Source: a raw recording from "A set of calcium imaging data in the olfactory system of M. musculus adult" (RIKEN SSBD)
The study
In vivo two-photon GCaMP imaging at several levels of the adult mouse olfactory system, comparing activity during nasal airflow (natural breathing, artificial sniffing or continuous flow) and during odors.

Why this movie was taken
It is one trial of a series on mechanosensory (airflow) responses, not selected for its content. It is thought to show olfactory sensory neuron cell bodies in the epithelium; site and an odor of unknown identity are inferred from the folder name 'OE_odor'. GCaMP brightens when calcium rises; variant and mouse line are not given. Artificial sniffing is inferred at one cycle per 0.6 s. No stimulus trace exists; odor onset near 49 s is inferred from sampled trials of the series. Both panels show the same 509 x 24 µm strip (0.66 µm per pixel). Top, gray: fluorescence. Bottom: dF/F against the 42-47 s mean, blurred; black no change, red +18%, yellow +48%, white +90% or more, blue -15%, cyan -30%. 282 frames, 0.106 s apart, each the mean of 3 scans, cover 30.0-59.8 s of a 60 s recording. Motion and bleaching are uncorrected; airflow may move the tissue.

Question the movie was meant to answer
Does fluorescence in these cell bodies change during artificial sniffing or around the presumed odor time, and if so where and when?

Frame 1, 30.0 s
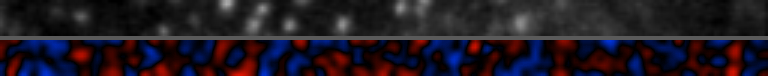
Olfactory sensory neurons probably make up this strip of nasal epithelium. Each sends a dendrite to the mucus surface, where cilia carry odorant receptors, and an axon to the olfactory bulb. From other work, receptor binding raises cAMP through Golf and adenylyl cyclase III, opening CNG channels. Calcium enters, a chloride current adds depolarization, and spiking raises calcium in the soma, where GCaMP reports it. Most mature neurons express one receptor type, so an odor should recruit a scattered subset. Some of these neurons also respond to airflow: in other work, airflow drove their axons in about half of the glomeruli examined (PMC13116878). The trial asks whether artificial sniffing, inferred at one cycle per 0.6 s, drives these cells before an odor presumed near 49 s. In awake mice some somata in this epithelium show calcium responses to individual breaths (PMC9354957), so sniff-locked ripples are possible as well as a sustained rise.

At this moment the population shows no coordinated response. About a dozen rounded, soma-sized bodies stand out from dimmer tissue, but their brightness could reflect resting calcium, GCaMP expression or focal depth. Small rises and falls against the later 42-47 s baseline are intermixed throughout and do not consistently match the bright somata, as expected from photon noise or slight tissue movement. One frame cannot show whether sniffing modulates any cell.

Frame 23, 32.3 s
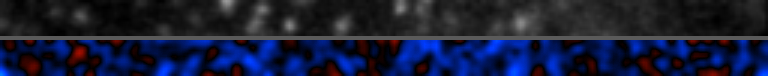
The neurons show no sustained, shared calcium rise over these 2.3 s; cells and dim tissue instead fall together briefly and repeatedly. Weak shared lows come at about 31.1-31.3 and 31.7 s, deviations are mixed at 31.9 s, and by 32.3 s most of the strip falls again, with mid-strip somata about 10% below the 42-47 s baseline and dim tissue about 3%. Abrupt dips that include the tissue between cells more probably reflect brief focal shifts, perhaps from airflow moving the epithelium, than neurons being silenced together. Any sniff-driven calcium change is either absent or too small to separate from them here.

Two cells keep offsets of their own. A dim soma near one end stays mildly above its later baseline at most moments, by about 7%, while the bright soma beside the hazier tissue sits about as far below its own. These offsets could be slow differences in resting calcium, but drift could produce them too, and neither shows an onset.

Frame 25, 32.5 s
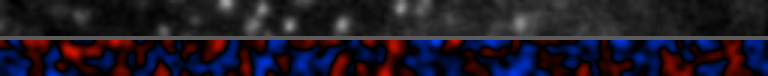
The neurons' shared dip ends almost as quickly as it began. Most of the strip is still below baseline at 32.4 s, but by 32.5 s small rises and falls are intermixed again, in cells and dim tissue alike. Somata that had really lost calcium would probably refill at different rates, over longer than one 0.1 s step. This rebound therefore supports a non-neuronal cause: a brief movement of the epithelium, or a fluctuation in excitation or detection. The shared lows at about 31.1-31.3, 31.7 and 32.3 s are spaced roughly like the inferred 0.6 s sniff cycle, which hints at airflow-driven movement, though so few weak lows cannot establish it.

No soma starts a calcium response here. The bright soma beside the hazier tissue stays below its later baseline after its neighbours recover, so its offset is at least partly separate from the shared dip. The dim soma near one end remains mostly slightly above its own, again without an onset.

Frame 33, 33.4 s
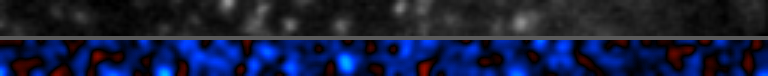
The epithelium probably shifts with the airflow again, while its neurons show no calcium response. Deviations are mixed at 32.5 s, lean low mid-strip at 32.9 s, are mixed again by 33.1 s, then fall across most cells and dim tissue by 33.4 s, more deeply than at 32.3 s. The lows at about 32.3, 32.9 and 33.4 s come 0.5-0.6 s apart, close to the inferred sniff cycle. That is the recurrence that would favour airflow-driven movement, although the middle one is weak and three lows do not establish a rhythm.

The fall is also uneven. Several somata dim and look softer-edged, two losing close to 30%, while the bright soma beside the haze stays conspicuous and the far end changes little. An excitation or detection fluctuation should reduce everything by a similar fraction, so movement or defocus fits better. Somatic calcium usually clears too slowly to produce such a drop in about 0.3 s.

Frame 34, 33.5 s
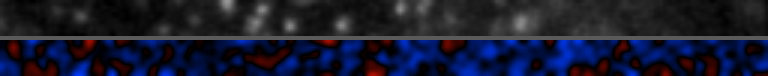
The epithelium probably settles back toward its earlier focal position, and no neuron begins a calcium response. Within 0.1 s the somata that had softened regain brightness and sharper edges, including the isolated mid-strip cell that had lost close to 30%. Refilling many cells with calcium in one step, with none rising clearly above its later baseline, is unlikely, so this rebound strengthens the movement reading.

Dim tissue between the somata also recovers, from a clear deficit to nearly its baseline. Defocus of small bodies alone should change such diffuse tissue less, so the shift may also bring a differently labelled depth into the plane or alter light loss on the way to it; a brief excitation change could still contribute. Recovery is incomplete: tissue around the bright soma beside the haze stays mostly low while much of the opposite side is mixed again, as uneven movement could produce. Any calcium modulation by sniffing would have to be separated from these swings.

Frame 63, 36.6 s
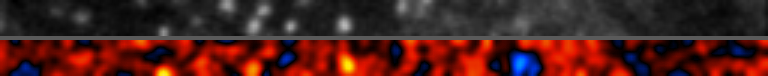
The epithelium probably makes its largest shift so far, bringing many neurons into better focus and one out of it, and a calcium response is not needed to explain it. Before it, cells and dim tissue dip together again at about 35.3 s, when the isolated mid-strip soma loses nearly a fifth, and at 36.4 s. Within 0.2 s of that second low most of the strip, dim tissue included, is above baseline. The isolated mid-strip soma and a small dim one reach roughly +50% at their brightest and look crisper, while the bright soma beside the haze fades into it by about a quarter.

That pattern roughly reverses 33.4 s, when other somata softened and this one stayed conspicuous, as expected if the tissue moved the opposite way in depth. An excitation change alone could not brighten and dim neighbours together. No rise of this size accompanied any earlier sniff cycle, so an occasional larger event, such as a deep breath by the animal, is a possible cause; that is a guess. A shared calcium rise in the haze or in some somata could still be added; persistence in the same cells after focus returns would support it.

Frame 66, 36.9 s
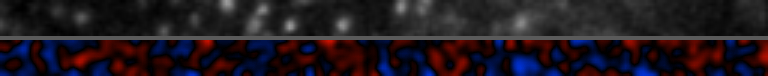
The epithelium probably slides back toward its usual focal position, and the neurons keep none of the rise seen at 36.6 s. The excess holds or strengthens slightly at 36.7 s, weakens by 36.8 s and is gone by 36.9 s, when cells and dim tissue are again mixed around their later baseline. The isolated mid-strip soma falls from roughly +50% to near zero, and the small soma at the strip's edge fades with it, though sideways movement could also carry that one out of view.

Meanwhile the bright soma beside the haze re-emerges from its surroundings, recovering part of its deficit as the others dim. This opposite, simultaneous return fits movement in depth. The persistence that would have supported a calcium rise is absent: GCaMP signals in somata usually decay more slowly than this 0.2 s collapse. A small, brief calcium component cannot be excluded. That soma's remaining deficit matches its earlier offset, with no new onset.

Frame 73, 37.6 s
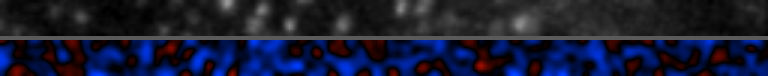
The epithelium probably moves in depth again, and its neurons show no calcium response. Cells and dim tissue stay close to their later baseline from 36.9 s, lean slightly above it by 37.4 s, then fall below it across most of the strip by 37.6 s, with mid-strip somata about 10% down. A swing through the whole population in about 0.2 s, dim tissue included, is poorly explained by calcium leaving each soma. Several mid-strip somata dim and soften with it.

The bright soma beside the haze is spared: it hardly changes as its neighbours fall, and so stands out more. That repeats the 33.4 s pattern, so its persistent offset probably owes something to focal position rather than to low resting calcium alone. A purely shared loss of excitation would not spare it.

This low comes about 1.2 s after the one at 36.4 s, near two inferred sniff cycles, with only a slight hesitation between them. The link to airflow remains unproven.

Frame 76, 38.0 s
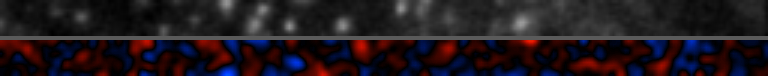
The epithelium probably completes one focal excursion and returns, with no neuron starting a calcium response. The somata dip further at 37.7 s, when several mid-strip ones soften and fall by about 15%, more at their centres. By 37.8 s they are sharper and the strip is mixed, and by 38.0 s it leans slightly above its later baseline, dim tissue included. Most of the recovery takes one 0.1 s step, too quick and too widely shared for somata to refill with calcium independently.

The bright soma beside the haze is again largely spared at the low point, then looks slightly less conspicuous as its neighbours sharpen, further evidence that it lies at a different depth. One mid-strip soma keeps a small deficit along one side at 38.0 s, more like slight lateral displacement than a change in the cell's calcium.

The lows at 35.3, 36.4 and 37.7 s are 1.1-1.3 s apart, near two inferred sniff cycles. The cycle between them leaves little trace, so airflow alone may not set their depth.

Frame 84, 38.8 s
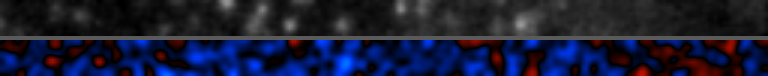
The epithelium probably shifts in depth once more, and its neurons again show no calcium response. Cells and dim tissue stay mixed around their later baseline until 38.6 s apart from a slight dip of several mid-strip somata at 38.2 s, begin to lean low mid-strip at 38.7 s, and fall across most of the middle by 38.8 s. One isolated mid-strip soma goes from slightly above its baseline to roughly a fifth below it in about 0.3 s, softening as it dims.

The fall is again uneven: the bright soma beside the haze stays conspicuous, with only mixed deviations around it, and the hazier far side leans slightly above baseline. A uniform loss of excitation would not spare them.

With the weak low included, the lows at 37.7, 38.2 and 38.8 s are 0.5-0.6 s apart, matching successive inferred sniff cycles. Their very unequal depths suggest that airflow, if it moves the tissue, is not the only influence.

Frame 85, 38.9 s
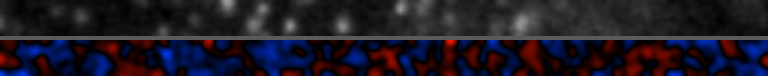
The epithelium probably returns most of the way to its usual focal position, and no neuron starts a calcium response. In this single 0.1 s step the isolated mid-strip soma recovers from roughly a fifth below its later baseline to near it, becoming brighter and more compact, and dim tissue around it turns from mostly low to mixed. Several other somata sharpen too. GCaMP can brighten quickly, so the speed of the rise alone does not exclude calcium entry, but the return follows an equally abrupt loss of focus, includes tissue between cells and overshoots in none of the clear somata.

Recovery is again uneven: tissue around the neighbouring cluster of somata stays mostly slightly low, while the bright soma beside the haze remains conspicuous, with little net change. This repeats the partial rebound at 33.5 s and favours uneven movement over a uniform excitation change. One more excursion does not settle whether sniffing causes it.

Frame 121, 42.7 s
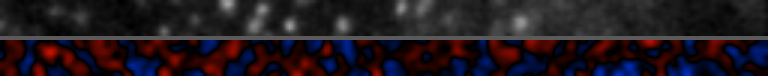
The neurons show no sustained calcium rise across these 3.8 s, about six inferred sniff cycles, so repeated sniffs build no visible summed response in these somata. Cells and dim tissue do keep dipping together, weakly: lows of about 4-8% in the mid-strip somata recur near 39.6, 40.6, 41.1, 41.6 and 42.4 s, with a slight shared lean above baseline around 40.2 s. Each reverses within a few tenths of a second and none leaves any soma higher, so small depth movements remain the likelier cause, although a small sniff-locked calcium ripple could hide among them.

The bright soma beside the haze behaves separately. It stays about 5% low through most of the interval and dims by about 15% at 41.4 s, mainly along one side, while neighbouring somata hold steady. Between 42.4 and 42.6 s it steps up to its later baseline. The lopsided loss and the abrupt step suggest local displacement or a small lasting change in position more than calcium, which is not excluded. The last 0.7 s fall within the baseline window itself, so they are weak evidence of stability.

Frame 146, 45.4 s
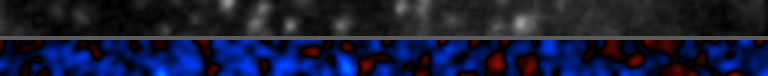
The epithelium keeps shifting in depth with a rhythm that matches the artificial sniff, and its neurons build no sustained calcium rise. Cells and dim tissue fall below baseline at 43.6 s, lean above it by 44.0 s, are mixed at 44.5 s, lean slightly above again at 45.0 s, then fall across most of the strip by 45.4 s. At both lows the mid-strip somata dim and soften, the isolated one by 13-16% and more at its centre, while the bright soma beside the haze stays conspicuous. That repeats 33.4 and 37.6 s.

Taken together since 30 s, the shared swings contain a sharp component at 0.60 s, about 3% in mid-strip somata, and a second near 0.9 s. In three repeat trials of the same strip the 0.6 s component returns at the same moment relative to the recording, as an externally timed airflow should, whereas the slower one varies from about 0.9 to 1.1 s and is probably the animal's own breathing. Two rhythms would explain why some sniff cycles show deep lows and others almost none. Since all these moments lie within the baseline window, small deviations say little about calcium.

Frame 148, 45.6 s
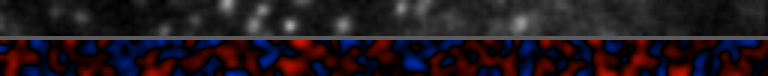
The epithelium probably slides back to its usual focal position over about 0.2 s, and no neuron starts a calcium response. Most cells and dim tissue are still below baseline at 45.5 s, although the isolated mid-strip soma already looks somewhat more compact. The larger step comes by 45.6 s, when that soma is brighter and sharper and the strip is mixed, leaning slightly above baseline. None of the clear somata stands out above this small, shared lean.

Recovery is not simultaneous. The hazy far side leans above baseline at 45.5 s, while most of the opposite side is still low. The bright soma beside the haze becomes softer and a little less conspicuous as the mid-strip somata sharpen, again the opposite direction. Uneven tissue movement explains both better than a uniform excitation change or calcium refilling many cells together. This single return adds nothing about sniff timing, and it falls inside the baseline window.

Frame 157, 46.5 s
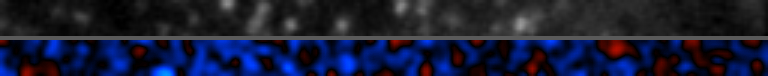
The epithelium probably makes another movement in depth, and its neurons show no calcium response. Cells and dim tissue stay mixed around baseline from 45.6 to 46.3 s, with a slight low lean of some somata at 45.9-46.0 s and a slight high one afterwards. By 46.5 s most of the strip has fallen, in a step of 0.1-0.2 s, quicker than many somata would be expected to lose calcium together. The mid-strip somata dim by about 13%, and two neighbouring ones blur into a single elongated body, a loss of focus or sideways smear that falling calcium would not produce. The bright soma beside the haze stays conspicuous and broadens, and the hazy side remains mixed.

The lows at 45.4 and 46.5 s are about 1.2 s apart, two sniff cycles, with at most a weak dip midway. That fits the 0.6 s airflow rhythm, with its depth changing from cycle to cycle, probably because the animal's own slower breathing also moves the tissue. No single low can be assigned to one cause.

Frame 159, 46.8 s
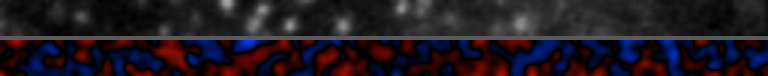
The epithelium probably returns to its usual focal position in two steps over about 0.2 s, and no neuron starts a calcium response. The two neighbouring mid-strip somata that had merged into one elongated body are separable again by 46.6 s, so the merging came from defocus or smear between averaged scans, not from a change in either cell's calcium. Brightness follows more slowly: cells and dim tissue still lean low at 46.6 s, especially toward the end away from the haze, and only by 46.8 s are they mixed with a slight lean above baseline. The isolated mid-strip soma becomes more compact and regains its loss.

The bright soma beside the haze stays conspicuous at 46.6 s, then softens and dims a little as the others finish recovering, the same opposite behaviour as at 45.6 s. No soma rises beyond the small shared lean, and this return, still inside the baseline window, does not distinguish airflow from breathing as the cause.

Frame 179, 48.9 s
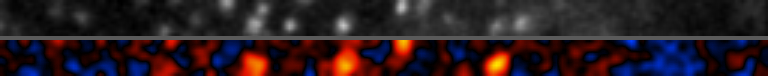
Four olfactory sensory neurons probably begin a calcium response, the first cell-selective rise in this trial. Until 48.1 s the population only fluctuates, including another shared low at 47.5 s. A dim soma next to the bright one beside the haze starts first: at 48.3 s it is already about 12% up while nearly every other cell and the dim tissue dip together. By 48.5-48.7 s it reaches about 25%, and the isolated mid-strip soma, one of the two that had merged and a soma at the strip's edge rise clearly too. By 48.9 s the four stand at roughly 30-50%.

Focus explains this poorly: the first cell climbs through a shared focal low, dim tissue stays mixed, unlike at 36.6 s, and several neighbours, including the other soma of that pair, barely change. A scattered subset is what odor receptor binding should recruit, with CNG-channel calcium entry and spiking probably raising somatic calcium. In three repeat trials the same cell leads at the same time, 48.3-48.4 s, so the trigger is externally timed. Odor is likely, with an onset slightly before the presumed 49 s, but an airflow change is not excluded.

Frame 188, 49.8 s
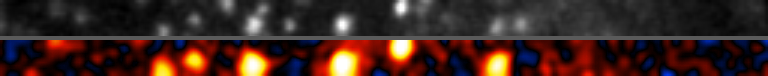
The responding olfactory sensory neurons keep accumulating calcium, and more cells join them. The four early responders climb steadily through this interval: the soma at the strip's edge and the dim one beside the haze lead, and the isolated mid-strip soma and the responding cell of the once-merged pair catch up by 49.7 s. All reach roughly 70-90%, near the display's ceiling. Two dim somata farther from the haze show gains from about 49.0 s and reach about 50-60% by 49.7 s. A seventh, at the strip's border toward the end away from the haze, rises slowly from about 49.0 s to roughly 20%.

The rise outlasts an inferred sniff cycle and survives slight softening of somata, supplying the persistence that favours calcium over focus. The bright soma beside the haze, the other cell of the pair and the soma between the responders stay near baseline. Such selectivity fits odor receptors differing between cells. The later cells may have less sensitive receptors or get odor later, though their dimness could hide an earlier onset. The haze itself gains about 4%, perhaps from responding cells or axons out of focus. Whether odor or changed airflow drives this remains unproven.

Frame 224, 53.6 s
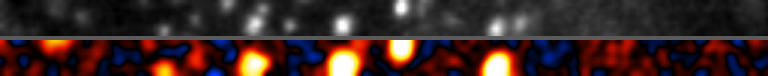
The responding neurons now separate in time course. Three strong cells reach their highest calcium by about 51.5-52 s and begin to ease by 53.6 s. The dim soma beside the haze, though first to start, keeps climbing throughout; resting at less than half the brightness of its neighbour, it now outshines it by more than half, while the neighbour stays near baseline. The two weaker cells peak at about 50.2-50.4 s, at roughly 60%, and at about 51.2 s, at 80-90% at its centre, then fall unevenly to roughly 20% and 45%. The seventh cell, at the strip's border, rises slowly to about 40%; the same cell brightens in three repeat trials, so drift is an unlikely cause.

Less sensitive receptors as odor fades, or adaptation through calcium-calmodulin feedback on CNG channels, could explain the early declines; continuing drive or slow clearance could explain the late climb. Most dim tissue stays near baseline while the haze keeps a 3-5% gain.

Focal movement continues: at 50.1 s three responders, the two weak cells and several non-responders all dim briefly. The 0.6 s ripple is no larger relative to brightness in the responders than before the response, so it gives no sign of added sniff-locked calcium.

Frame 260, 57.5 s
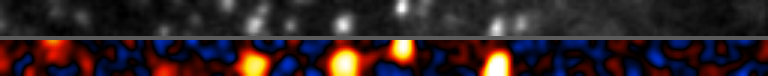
Most responding sensory neurons are now clearing calcium, but one is not. Compared with about 53 s, the three strong cells away from the haze, the isolated mid-strip soma, the one at the strip's edge and the responding cell of the once-merged pair, lose a similar share of their response, roughly 15-20% by 56 s. The dim soma beside the haze reaches its maximum only at about 54-55 s and then barely eases. The two weaker cells fall proportionally more, from about 40% and 25% to near 25% and 10-15%, while the seventh cell at the strip's border hardly declines.

At 57.2 s responders and several non-responding somata dip together, and they are only partly recovered at 57.5 s, so the low values at this moment combine slow decay with a focal shift. The slow decline itself is confined to responders: non-responding somata stay mixed around baseline between dips, so bleaching does not explain it. Fading receptor drive, adaptation, and calcium extrusion with slow GCaMP unbinding could all contribute; without the stimulus end time they cannot be separated. Different receptor sensitivities might keep some cells driven longer.

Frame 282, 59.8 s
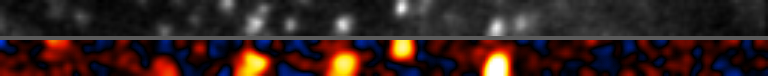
The responders keep clearing calcium slowly, with tissue movement superimposed, and the strong ones remain far above baseline at the end. The isolated mid-strip soma, the one at the strip's edge and the responding cell of the once-merged pair decline together and finish at about 50-60% of their peak rise. The dim soma beside the haze, still at the dF/F ceiling, has also begun to fall in raw fluorescence but keeps about 80%. The seventh cell keeps about three quarters, whereas the two weaker cells are down to about a third and a fifth.

Responders dip together at about 58.0 and 59.0 s, and several non-responding somata dim with them. These lows are about 1 s apart, nearer the animal's probable breathing than the 0.6 s sniff. Shared softening makes focal movement likelier than synchronized calcium changes. The last moment falls in another slight dip, so its values understate the slow level.

The selective, lasting rise from about 48.3 s is thus the trial's only convincing calcium response. Three repeat trials recruit the same cells at the same time and keep the same order of decay, so these differences belong to the cells. It is compatible with odor, but without a stimulus trace airflow cannot be ruled out.

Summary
Olfactory sensory neurons detect odorants with receptors on their cilia. In other work, receptor binding raises cAMP and opens CNG channels, and the resulting calcium entry and spiking raise somatic calcium, which GCaMP reports. From 30 to about 48 s these neurons showed no convincing calcium response. Abrupt, shared swings (lows such as 33.4, 35.3, 37.7, 38.8, 45.4 and 46.5 s, a high at 36.6 s) also involved dim tissue and changed cell sharpness, so the epithelium was probably moving in depth. The swings contain a 0.60 s rhythm that keeps the same timing in three repeat trials, as artificial sniffing should, and a slower one near 0.9-1.1 s, probably the animal's breathing. From 48.3 s one dim soma beside the haze brightened, and by 48.5-48.9 s three more followed. All reached roughly 70-90% by 49.7 s. Two weaker cells and a slow seventh joined from about 49.0 s. Three strong cells peaked by about 52 s and the first only at 54-55 s; the weaker two peaked at 50-51 s and declined soonest. At 59.8 s the strong responders were still well above baseline among largely unchanged neighbours.

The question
Yes around the presumed odor time; only partly during sniffing. Near 48.3-49.8 s fluorescence rises selectively in four somata, in two weaker ones and slowly in a seventh at the strip's border; 59.8 s against 46.8 s shows its persistence. Three repeat trials recruit the same cells at the same time, so the rise follows an externally timed stimulus. During sniffing before that, fluorescence does ripple at the sniff period, by about 3% in mid-strip somata. The ripple also appears in dim tissue and in cells that never respond, accompanies changes in sharpness and spares the bright soma beside the haze, so movement is its likelier cause. No sustained neuronal rise appears, and a small sniff-locked calcium signal beneath the movement cannot be excluded. Without a stimulus trace, odor is a likely cause of the late response, but an airflow change remains possible.

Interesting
1. Resting brightness does not predict response. A dim soma becomes one of the brightest, while its brighter neighbour stays near baseline, and the repeats show the same contrast. Receptor identity probably matters more than resting calcium or GCaMP level, though dF/F favours dim cells. Confidence: high for the contrast, low for the cause. Test: a calcium-insensitive co-label, several odors, and forskolin to check that silent cells can respond.

2. Each cell has its own reproducible time course. The dim soma beside the haze starts first yet peaks last, and keeps about 80% of its rise at the end; three strong cells keep 50-60%, and the two weaker cells about a third and a fifth. Receptor sensitivity, adaptation or calcium clearance could set this. Confidence: high for the differences, low for the cause. Test: repeated trials across odor concentrations and durations, with onset, peak and decay measured per cell.

3. The strong cells remain elevated about 11 s after onset. This could reflect lingering odor in mucus, continuing receptor drive, or slow calcium clearance. Confidence: high that it persists, low for why. Test: record odor delivery, vary its duration, and use a faster indicator or block calcium extrusion.

